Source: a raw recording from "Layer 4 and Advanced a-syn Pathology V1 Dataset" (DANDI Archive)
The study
Alpha-synuclein preformed fibrils, which seed Lewy-like aggregates, were injected into mouse primary visual cortex (V1). Neuronal calcium was then imaged in vivo, in layer 4 at 3-6 months and in another mouse line at an advanced stage (11-13 months).

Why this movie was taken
It is one of many runs collected to follow V1 activity after injection. It shows live Scnn1a-Cre:GCaMP8s mouse 1095 in a spontaneous activity run, 4 months after injection; whether this mouse got fibrils or was a control is not stated. Two-photon imaging shows GCaMP8s, targeted mainly to layer 4 excitatory neurons; it brightens when they fire and does not label aggregates. Left: fluorescence, fixed contrast. Right: dF/F above each pixel's 30th percentile in this clip, black 0% to white +110%; fine speckle is noise and embossed edges are tissue motion. Raw rate 10 Hz; four raw frames averaged per movie frame (0.4 s), so faster events are blurred. The clip is 59.6 s (150 frames) from raw frames 1061-1660 of 3000, rigidly aligned, smoothed and downsized. Bleaching is uncorrected. Scale and wakefulness are not given; orientation may be rotated or mirrored.

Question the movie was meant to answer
What spontaneous calcium activity, if any, do the labelled V1 neurons show, and how is it distributed over cells and time?

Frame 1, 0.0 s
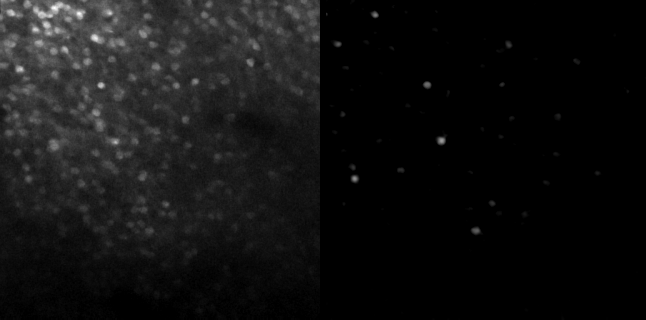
The excitatory neurons of layer 4 in mouse V1 are the cortex's main receivers of visual input from the thalamus, and they excite one another and pass activity on, chiefly to layer 2/3, while local inhibitory cells, not targeted here, keep their firing sparse. Each action potential opens voltage-gated calcium channels, and GCaMP8s in the cell body brightens as it binds the calcium, then fades over a fraction of a second or longer as the calcium is cleared. With no stimulus programmed, firing should come from ongoing thalamic drive, recurrent excitation and brain state. Seeded alpha-synuclein aggregates could disturb that balance by impairing synapses or killing cells, but this mouse's treatment is unstated and GCaMP cannot show aggregates.

At this moment the network is sparsely active. Only about half a dozen of the many labelled somata stand clearly above their own baseline, scattered among quiet neighbours, and nothing suggests a population-wide burst. Part of the quiet is optical: the whole field, including its barely labelled margin, is about 18% dimmer than is usual for this clip, so weakly active cells sink below the dF/F baseline. Allowing for that, the same half-dozen neurons still stand out, so the sparseness is real but its darkness is exaggerated. Resting fluorescence falls off across the field, probably from uneven expression, a tilted plane or poorer optical access, so cells in the dim region may be under-detected rather than silent or lost.

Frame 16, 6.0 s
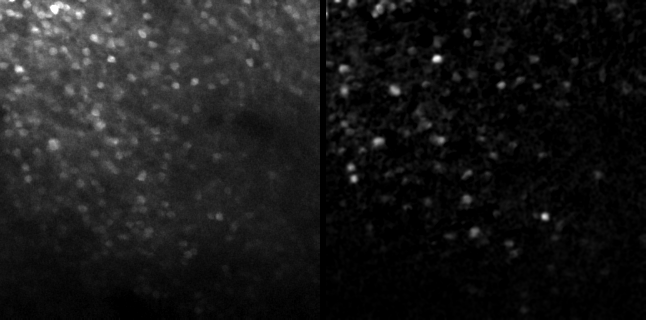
Layer 4 has moved from sparse firing to a busier state in which different neurons take turns. By 2.0 s roughly twice as many somata are strongly active as at 0.0 s. The faint haze that comes up between cells at the same time is mostly not calcium: the field brightens by about 6-13% between 0.8 and 2.0 s, in the barely labelled margin as well as in dense tissue, which neuronal firing would not do. The network then stays active without firing as one burst. In a neighbouring pair of cells, one fades by 0.8 s, then both are bright by 2.0 s and weaken slowly. A cell in the dimmer region switches on at 2.0 s and peaks around 3-4 s, when its signal roughly doubles its baseline. Signals lasting 3-4 s probably need repeated spikes, since GCaMP8s usually decays faster after a single one.

Several other neurons are bright by 4.4 s, two of them jumping within a single 0.4 s step. The tissue shifts at that same step, so a change in focal depth could account for part of their rise, although they stay raised when the alignment briefly reverts at 5.2 s. Shared thalamic drive, recurrent excitation or rising arousal could explain the busier state, and the shift may mean the animal moved. Strong single-cell signals beside unchanged neighbours are the safer evidence of firing.

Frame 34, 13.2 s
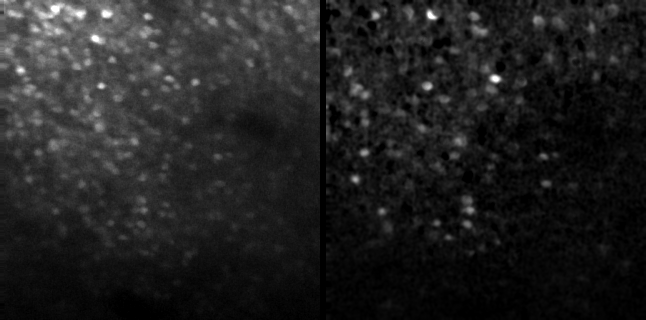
Layer 4 keeps handing activity from cell to cell until about 10.8 s, with no synchronous burst. One neuron stays bright from 6.0 to 10.8 s, strongest around 7-8 s, which suggests repeated spiking. Two others rise sharply between 8.4 and 9.6 s and persist at 10.8 s. A thin process leading from one of them lights up with its soma at 9.2-10.0 s, probably a dendrite carrying calcium from back-propagating spikes or synaptic input. Neighbours stay near baseline, so these are convincing single-cell events.

By 12.0 s most of these signals have dropped together and the remaining ones look smeared, so the tissue is moving. At 13.2 s a diffuse rise fills the well-labelled tissue, with soma-sized spots below baseline and a jagged alignment edge. Most of this rise is not calcium: from 12.0 s even the barely labelled margin brightens by about 13-15%, against 14-21% in labelled tissue, so at most a small remainder can belong to axons and dendrites. The dark spots fit neurons displaced from the imaging plane. The brightest soma at 13.2 s was not evident in the resting fluorescence at 8.4 s, while a soma close beside it has dimmed, so it has probably moved into focus, perhaps firing as well.

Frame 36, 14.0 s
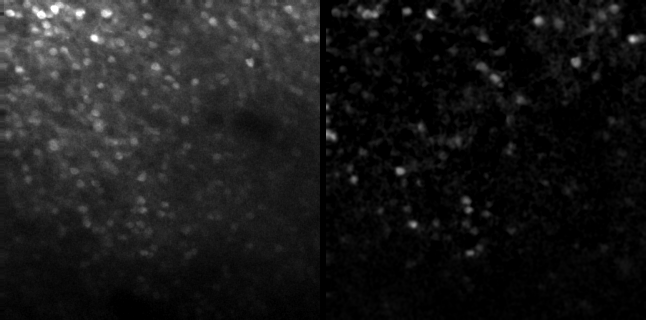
Layer 4 is back to sparse, cell-by-cell firing, but it is now being viewed in a somewhat different plane. The broad rise of 13.2 s weakens at 13.6 s and is mostly gone by 14.0 s. The barely labelled margin loses about 4-5% and the brightly labelled tissue about 10%, so roughly half of the fall is a field-wide change in brightness and the rest may be refocusing or calcium leaving axons and dendrites. The tissue has not simply settled back: many small, sharp somata are now visible that were absent or blurred at 12.0 s, and some earlier ones have faded.

Two somata that stood out at 13.2 s fade over the same interval, so their brightness could have been brief firing or a passing change in focus. A better candidate for firing is a neuron near baseline at 13.2 s, faint at 13.6 s and clearly bright at 14.0 s, just as its surroundings darken. Another, beyond the dense group, also climbs steadily. Both could still owe something to the new plane. A neighbouring pair stays raised but wanes, so activity still rests with scattered individuals rather than a synchronous population.

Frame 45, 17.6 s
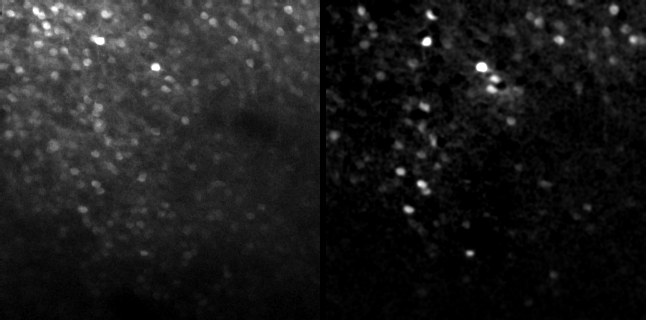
Layer 4 does not really fall silent at 15.2 s, although nearly every soma and the tissue between them sink toward baseline. The whole field, barely labelled margin included, dims by 15-19% between 14.0 and 15.2 s, most of it within one 0.4 s step. A pause in firing should spare tissue with little sensor, so this is mainly optical. Allowing for it, about as many neurons are active as at 14.0 s, and several, including the neuron active since 14.0 s and one beyond the dense group, are still clearly raised.

From 16.0 s new bouts build at different times. One neuron, modestly raised since 13.6 s, brightens by 16.0 s, saturates the dF/F scale by 16.4 s and is still there at 17.6 s, so it is probably firing repeatedly. Another is faint at 16.4 s and saturated by 16.8 s, and a more distant pair climbs gradually. The neuron active since 14.0 s weakens by 17.6 s. Local haze around the first cell may be calcium in its dendrites or in nearby axons.

Two cells beside it also brighten, which could reflect shared input. However, a soma-sized dip persists next to them where a neuron was visible at 14.0 s, so tissue displacement may have brought the slower riser into focus.

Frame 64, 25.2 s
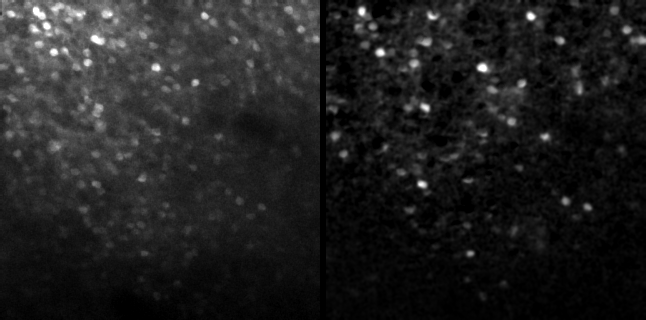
Layer 4 becomes busier through a slow turnover of neurons while a few keep firing; around 20-23 s about a sixth of the neurons that are ever clearly active are strongly raised at once. The neuron that saturated at 16.4 s is still strongly bright at 25.2 s. Nine seconds far outlasts GCaMP8s decay, so it probably spikes repeatedly, though one such cell cannot be called pathological. Another strong neuron fades between 20.0 and 22.8 s, and in a neighbouring pair one partner declines while the other persists. Others take over: one climbs from 21.6 to 25.2 s, another is strong by 24.0 s, and two in the dimmer region brighten late, so at least some cells there can still respond.

A weak haze also builds between cells by about 20-22 s. It is mostly a field-wide brightening of 6-9%, as large in the barely labelled margin as in dense tissue, so widespread axonal and dendritic calcium is not needed to explain it. A local patch beside the saturated neuron remains about 20% above its surroundings for several seconds and is a better candidate for active processes. Soma-sized dips persist throughout, which suggests the imaging plane is still displaced. The dip beside the saturated neuron shrinks after about 22 s as its two neighbours weaken, supporting displacement as part of their earlier rise.

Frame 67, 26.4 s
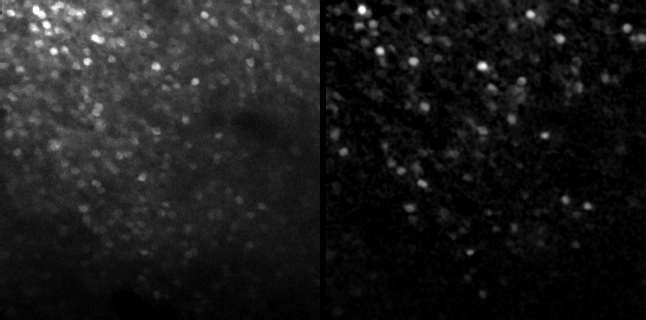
Layer 4 eases back toward sparser firing as several neurons finish their bouts and few clear new ones join. In the well-labelled tissue, two strongly active somata dim stepwise from 25.2 to 26.4 s while others nearby hold steady. This staggered loss fits calcium being pumped out and buffered after spiking slows, better than one uniform loss of focus. The long-active neuron remains among the brightest, so it is probably still firing, and one cell farther off strengthens modestly. The pair in the dimmer region stays raised but weakens a little.

The haze between cells behaves differently: much of it is gone by 25.6 s, along with crescent-shaped signals at cell edges, while somata shift slightly together. That supports tissue displacement as part of the haze, although axonal and dendritic calcium could also have fallen. A local patch of haze beside several active cells outlasts the rest, perhaps reflecting activity in their processes.

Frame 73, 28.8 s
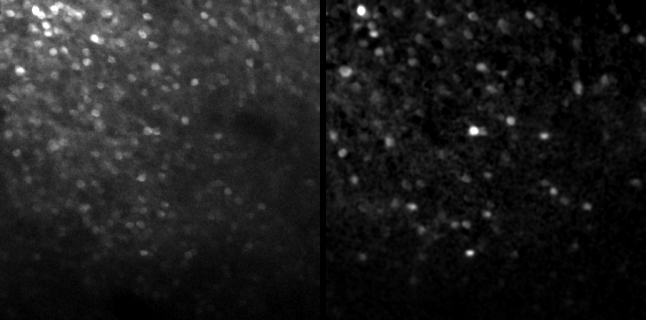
Layer 4 swaps one set of active neurons for another, but the exchange coincides with a bout of tissue movement, so only part of it can be read as firing. Until 27.2 s the earlier bouts mostly persist or wane. At 27.6-28.0 s somata smear and many signals drop. The neuron saturated at 16.4 s, still strong at 27.2 s, loses about a third of its signal in that first step and is weak by 28.8 s; more than 10 s of probable repeated spiking is ending, or the cell is leaving focus. The soma-sized dips present earlier in the well-labelled tissue have gone by 28.8 s while several earlier active cells remain dim and others have appeared, so the imaging plane has probably changed rather than returned to where it was just before.

The strongest candidate for firing is a neuron beside a weakly active cell: it jumps from about 30% to the top of the dF/F scale within one 0.4 s step at 28.0 s and holds through 28.8 s, probably through repeated spikes. A second neuron peaks at 28.0-28.4 s and then declines, like a brief burst. Another brightens sharply by 28.8 s. A cell in the dimmer region that had dropped out at 28.0 s recovers by 28.8 s, which focus explains as well as firing. If the animal moved, arousal could have recruited some of these cells, but behaviour is unrecorded here.

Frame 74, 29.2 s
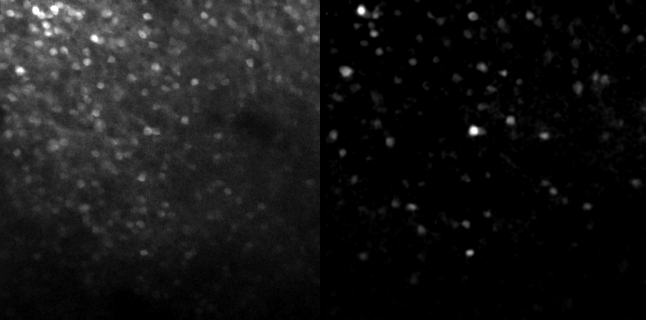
Layer 4 keeps most of its active neurons while the whole field dims within one 0.4 s step. Fluorescence falls by about 9-13% almost equally everywhere, in densely labelled tissue, in the dim region and in the barely labelled margin. Calcium leaving axons and dendrites after a pause in drive should be largest where the sensor is densest, so this is mainly an optical change and not a network lull.

Against this drop, the neuron saturated since 28.0 s remains saturated, which strengthens the case that it is still spiking or carrying a high calcium load; its weak neighbour fades slightly. Once the shared dimming is allowed for, the cell that recovered in the dimmer region and the one that brightened sharply at 28.8 s have hardly changed, although both look weaker. A few other neurons do lose signal beyond the shared fall, as expected if their spiking is slowing. No strong new responder appears.

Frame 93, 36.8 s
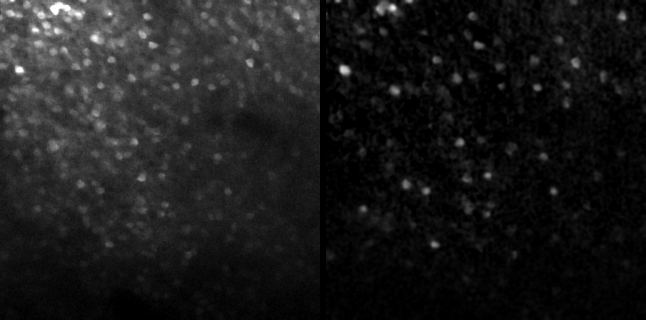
Layer 4 passes activity to a new set of neurons after a real but exaggerated thinning of activity. At 30.4 s almost every soma and the tissue between them look dark because the whole field, margin included, is about 20% dimmer than at 28.8 s, and brightness is back by about 31.2 s. Allowing for that, the neurons active at 29.2 s have still lost a third or more of their signal by 30.4 s, with few new ones to replace them, so firing probably did wane as the previous bouts ended, although these cells may also be leaving the imaging plane.

The formerly saturated neuron recovers only partly at 31.2-31.6 s and is near baseline by 34.4 s, while another neuron brightens and stays strong through 36.8 s. This divergence suggests that the first cell's bout ended as calcium was cleared, while the other probably kept spiking. New responders are staggered: one climbs from 32.8 to 35.6 s, and another is strongly bright by 34.4 s beside a steadier neighbour, then fades like a brief burst. A cell in the dimmer region also brightens by 34.4 s and persists. The alignment offset present from 31.6 s onward means that some exchange of cells could reflect a new focal plane.

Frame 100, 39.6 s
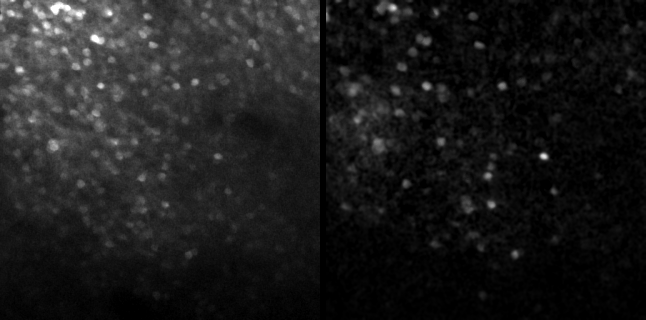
Layer 4 keeps up its staggered turnover, as one long bout ends and new ones begin. The strongest neuron at 36.8 s, in the well-labelled tissue, starts dimming by 37.6 s and is weak by 39.6 s. That gradual decline fits calcium being cleared after spiking slows. Another neuron holds until 37.6 s, then is nearly gone at 38.4 s, just as streaks suggest the tissue moved, so focus may have hastened its loss.

A cell bordering the dimmer region, weak at 37.2 s, jumps at 37.6 s and stays bright to 39.6 s, probably through repeated spikes. Its rise precedes the streaks, which makes it strong evidence of firing. A second neuron, a faint ring at 37.6 s as expected when GCaMP8s is excluded from the nucleus, is bright by 38.4 s and then fades slightly.

From 38.8 s haze builds in one patch of well-labelled tissue along with a few blurred somata. Local axonal and dendritic calcium could do this, as could uneven tissue tilt or out-of-focus cells. It is not a population-wide burst.

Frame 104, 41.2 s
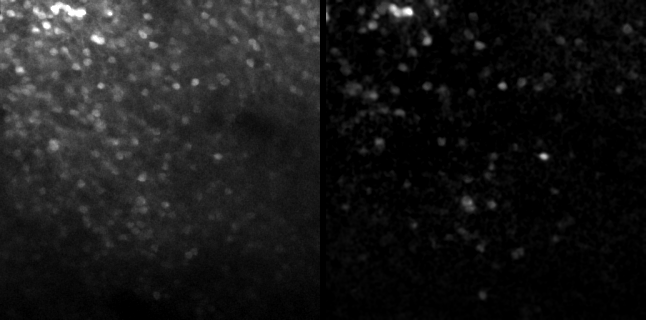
Layer 4 keeps exchanging active neurons, and the strongest new activity appears in a tight cluster of its most brightly labelled cells. One soma there climbs from about 30% at 40.4 s to the top of the dF/F scale at 41.2 s, and the cell next to it rises with it to about 75%. Two more neighbours, already raised by 50-70% for some seconds, gain less. This probably reflects near-coincident spiking in two cells, from shared input or mutual excitation, though one cell shifting into focus or light spreading from the brightest could exaggerate it.

A neuron elsewhere in the well-labelled tissue is weak at 39.6 s, bright at 40.0-40.4 s and weak again by 41.2 s, as expected for a brief burst followed by calcium clearance. Several other somata wane over the same interval, while the cell bordering the dimmer region remains bright, so it is probably still firing.

The patch of haze resolves into a row of distinct somata at 40.0 s, then they fade. That sharpening suggests blurred cell bodies contributed to the haze, not only axons and dendrites. At 41.2 s the central background darkens while one flank gains faint signal, so a focal shift may account for some of the fading.

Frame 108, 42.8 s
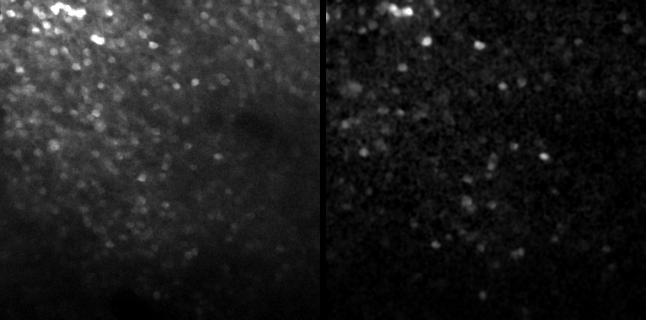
Layer 4 keeps a few neurons firing while two already-active ones surge together. In the well-labelled tissue, these two separate somata stay moderately raised through 42.4 s, then brighten sharply within one 0.4 s step to 42.8 s, each roughly doubling its signal. That is probably renewed spiking on top of residual calcium, and the shared timing could reflect common input or chance. A weak haze rises in the same step, by about 8% in the most brightly labelled tissue but only 1-3% in the barely labelled margin. Unlike a change in illumination, this rise follows the sensor, so it could be axonal and dendritic calcium or a focal change. It explains only a small part of the two cells' gain.

The brightest cell of the tight cluster stays near the top of the dF/F scale, which makes sustained firing more likely than a momentary focus shift; its neighbours remain moderately raised. The cell bordering the dimmer region also stays bright, more than 5 s after its onset. A smaller neuron strengthens from 41.6 to 42.8 s as its neighbour weakens, which could be a handover of activity or slight displacement. Two other somata sink toward background by 42.8 s, consistent with calcium clearance.

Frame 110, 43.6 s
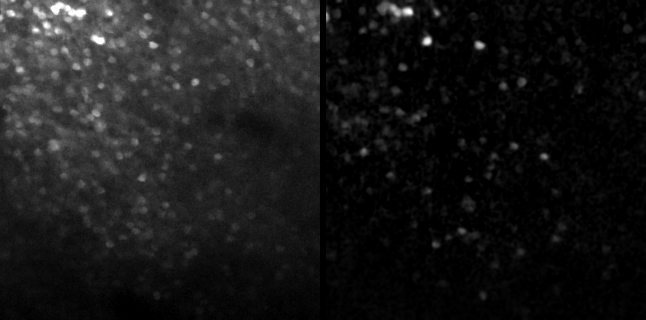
Layer 4 settles back toward sparse firing, with a few neurons holding their activity as the weak signal around them drains away. The two somata that surged at 42.8 s stay strongly bright, one reaching the top of the dF/F scale by 43.2 s. Their hold while the haze falls, mostly between 43.2 and 43.6 s, supports real spiking and shows that the shared background contributed little to their rise.

The cell bordering the dimmer region loses about a third of its signal over both steps but remains clearly raised. After some 6 s of activity its spiking may be slowing, or this may be a brief pause; part of the loss is shared with the background. In the tight cluster, the brightest soma stays near the top of the scale while the others slip by an amount that the shared fall largely accounts for, so this moment says little about whether those neighbours are locked together.

Several faint somata appear as others dim, including a few below the well-labelled tissue. These changes are small and coincide with the fall in haze, so a slight focal shift explains them as well as new firing does.

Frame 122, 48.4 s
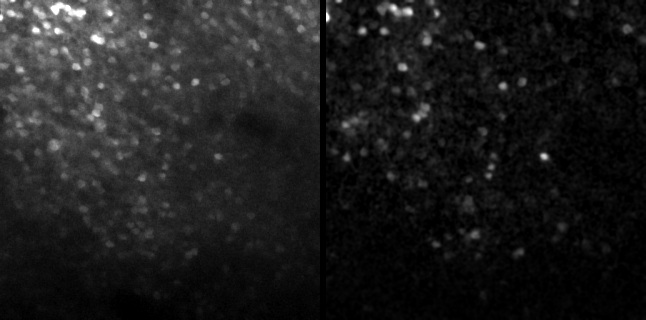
Layer 4 picks up again through staggered bouts in small neighbouring groups. By 45.2 s two nearby neurons in the well-labelled tissue, barely visible at 44.4 s, are clearly raised, then dim over about 3 s, as expected for brief spiking followed by calcium clearance. A short column of adjacent somata climbs over the same period, peaks at 45.2-46.0 s and wanes more slowly. Another small group is faint until 46.0 s, then strengthens to 48.4 s, when a separate, previously weak neuron is also bright after climbing for about a second. Neighbours rising together could share thalamic input or excite one another, but closely packed cells can also share out-of-focus light.

Of the pair that surged at 42.8 s, one holds until 45.2 s and then fades, while the other weakens early and plateaus, so their firing diverges. The neuron bordering the dimmer region that had weakened at 43.6 s recovers by 44.8 s and is stronger than before by 46.8 s. Its dip was therefore a lull within one long bout, which began at 37.6 s and probably reflects repeated spiking. Weak haze waxes and wanes across the field, so only the larger somatic changes are secure.

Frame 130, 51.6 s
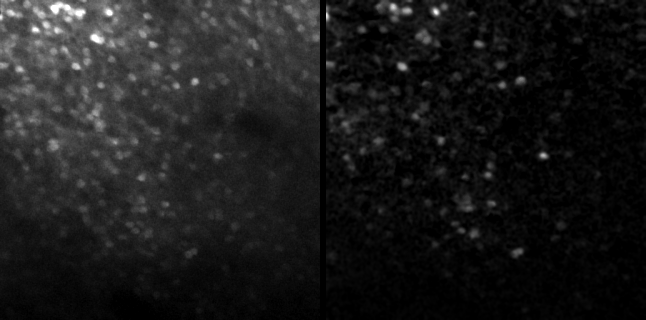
Layer 4 holds a low, sparse level of activity, with a few neurons firing on while a local group falls quiet. The tight group of neighbouring somata active at 48.4 s dims mostly by 49.6 s, lingers faintly and is weak by 51.6 s. This fits spiking that slows, with occasional spikes delaying calcium clearance.

Elsewhere, one neuron in the well-labelled tissue stays strongly bright, peaking at 50.0-51.2 s. The cell bordering the dimmer region dips by about a quarter near 49.6 s and recovers, so it is still firing repeatedly about 14 s after its onset. A cell beside the brightest cluster strengthens by 49.6 s and remains high. A close pair in the dimmer region is faint at 49.6 s, rises by 50.0-50.8 s and persists, more evidence that cells there can respond. The haze drops by 48.8 s while these somata hold, so it is not needed to explain them.

At 51.6 s streaks return and somata shift slightly. A newly visible soma and one that suddenly looks doubled may therefore reflect tissue displacement rather than firing.

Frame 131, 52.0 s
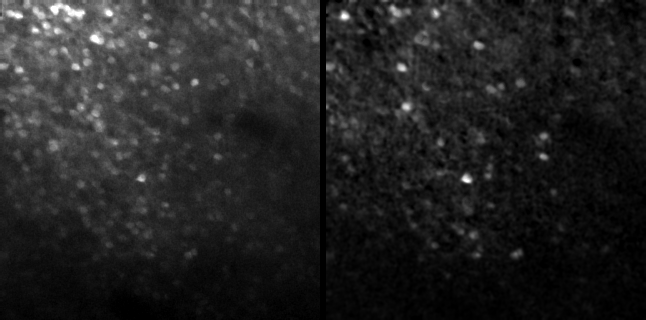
Layer 4 gains several strong responders in the same 0.4 s step, as the tissue movement that began at 51.6 s continues. The clearest is a neuron low in the well-labelled tissue: its soma is already visible at 51.6 s with little signal above baseline, then reaches nearly the top of the dF/F scale by 52.0 s. Because the cell was already in the imaging plane and its gain far exceeds that of its surroundings, a short volley of spikes is the likely cause.

At least three other neurons, well separated from it and from one another, jump in the same step: one in the well-labelled tissue whose soma was also faintly visible beforehand, one among the most strongly labelled cells, and one near the dimmer border. Movement-linked arousal or a brief shared thalamic drive could recruit such scattered cells together, though a focal change could add to some of them. They remain a small minority, so this is a coordinated onset in a few neurons and not a population burst.

Haze rises at the same time, but fluorescence increases by 6-10% everywhere, barely labelled margin included, so most of it is a field-wide brightness change and not network-wide calcium. Crescents at cell edges again show slight displacement. The cell bordering the dimmer region dims as its neighbour appears, so the apparent end of its bout is uncertain.

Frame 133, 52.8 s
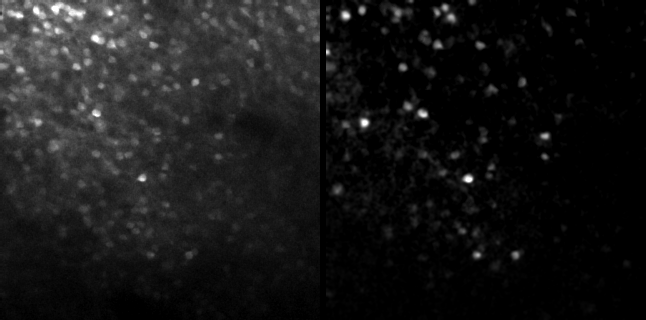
Layer 4 recruits several more neurons while the field around them darkens. The neuron that rose low in the well-labelled tissue at 52.0 s is at the top of the dF/F scale through 52.8 s, supporting real firing over a passing focus change. The clearest new responder is still moderate at 52.4 s and saturated one step later, probably through a short volley of spikes.

In a neighbouring pair, one neuron peaks at 52.4 s and then falls sharply, while its partner climbs through both steps. Staggered spiking could produce this handover, but adjacent cells trading brightness during movement also fits slight displacement. Another soma among brighter-labelled cells rises stepwise.

The haze thins by 52.4 s and is largely gone by 52.8 s, except along one flank. Fluorescence falls by 11-15% over these two steps in every part of the field, barely labelled margin included, so the haze was mainly a shared brightness change and little of it need be axonal or dendritic calcium. Rises against this loss are the safest evidence of firing. At the dimmer border, one of the two cells strengthens to 52.4 s and stays raised as the other fades, so activity there continues.

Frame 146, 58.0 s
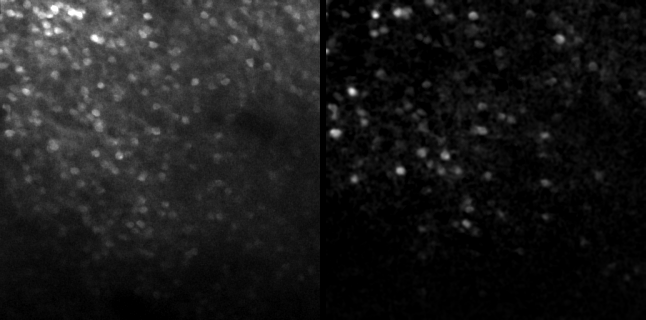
Layer 4 hands activity to a fresh set of neurons across a field-wide dip in brightness. By 53.6 s most somata and the tissue between them dim, and the field recovers by about 55.2 s. The barely labelled margin loses about 13-15% by 54.0 s but the brightest tissue only about 5%, the reverse of what a pause in firing would do, so the dip is mainly optical. Allowing for it, about as many neurons are active at 53.6-54.4 s as just before.

One neuron brightens from 54.0 s while its surroundings remain dark, so it is probably spiking. A nearby cell jumps by 55.2 s and is largely faded by 57.2 s, as expected for a brief burst followed by calcium clearance; the first fades more slowly. Another neuron climbs from 54.4 s, is strongest at 56.8-57.2 s and is still bright at 58.0 s, suggesting repeated spikes. Others appear by 58.0 s, including one in less densely labelled tissue.

The neuron that surged at 52.0 s declines steadily and is lost by about 57.6 s, so its bout has ended. The one saturated at 52.8 s falls by about half within 1.6 s, then hovers at 30-50% to 58.0 s, so occasional spikes may be holding its calcium up.

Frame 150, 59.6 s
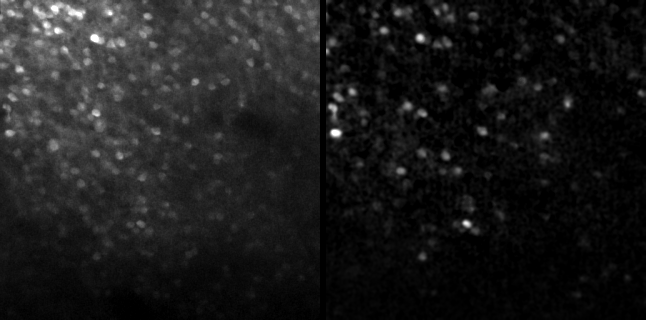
Layer 4 ends the clip as it has behaved throughout, with staggered bouts in scattered neurons and small neighbouring groups rather than a population burst. A neuron low in the field, away from the dense group, climbs steadily from about 40% at 58.0 s to 70% at 58.8 s and is among the strongest at 59.6 s; such a ramp over about a second suggests spikes adding up faster than calcium is cleared. Another neuron, already visible among the brightly labelled cells, has little signal above baseline until 58.8 s, then jumps at 59.2 s and strengthens by 59.6 s, probably through a volley of spikes. Nearby somata also rise from 58.8 s, and a close pair elsewhere climbs from 58.8 to 59.2 s and holds. Shared input could link such neighbours.

One strong neuron fades from 58.8 s, as expected when spiking slows, while another nearby stays saturated from 58.4 s. A hooked structure next to it also brightens, perhaps a process or touching cells. A neuron bordering the dimmer region strengthens by 58.8 s and persists, and one farther into it rises from 59.2 s.

Weak haze and soma-sized dips at 58.8-59.2 s again suggest slight displacement, so the fainter newcomers remain uncertain.

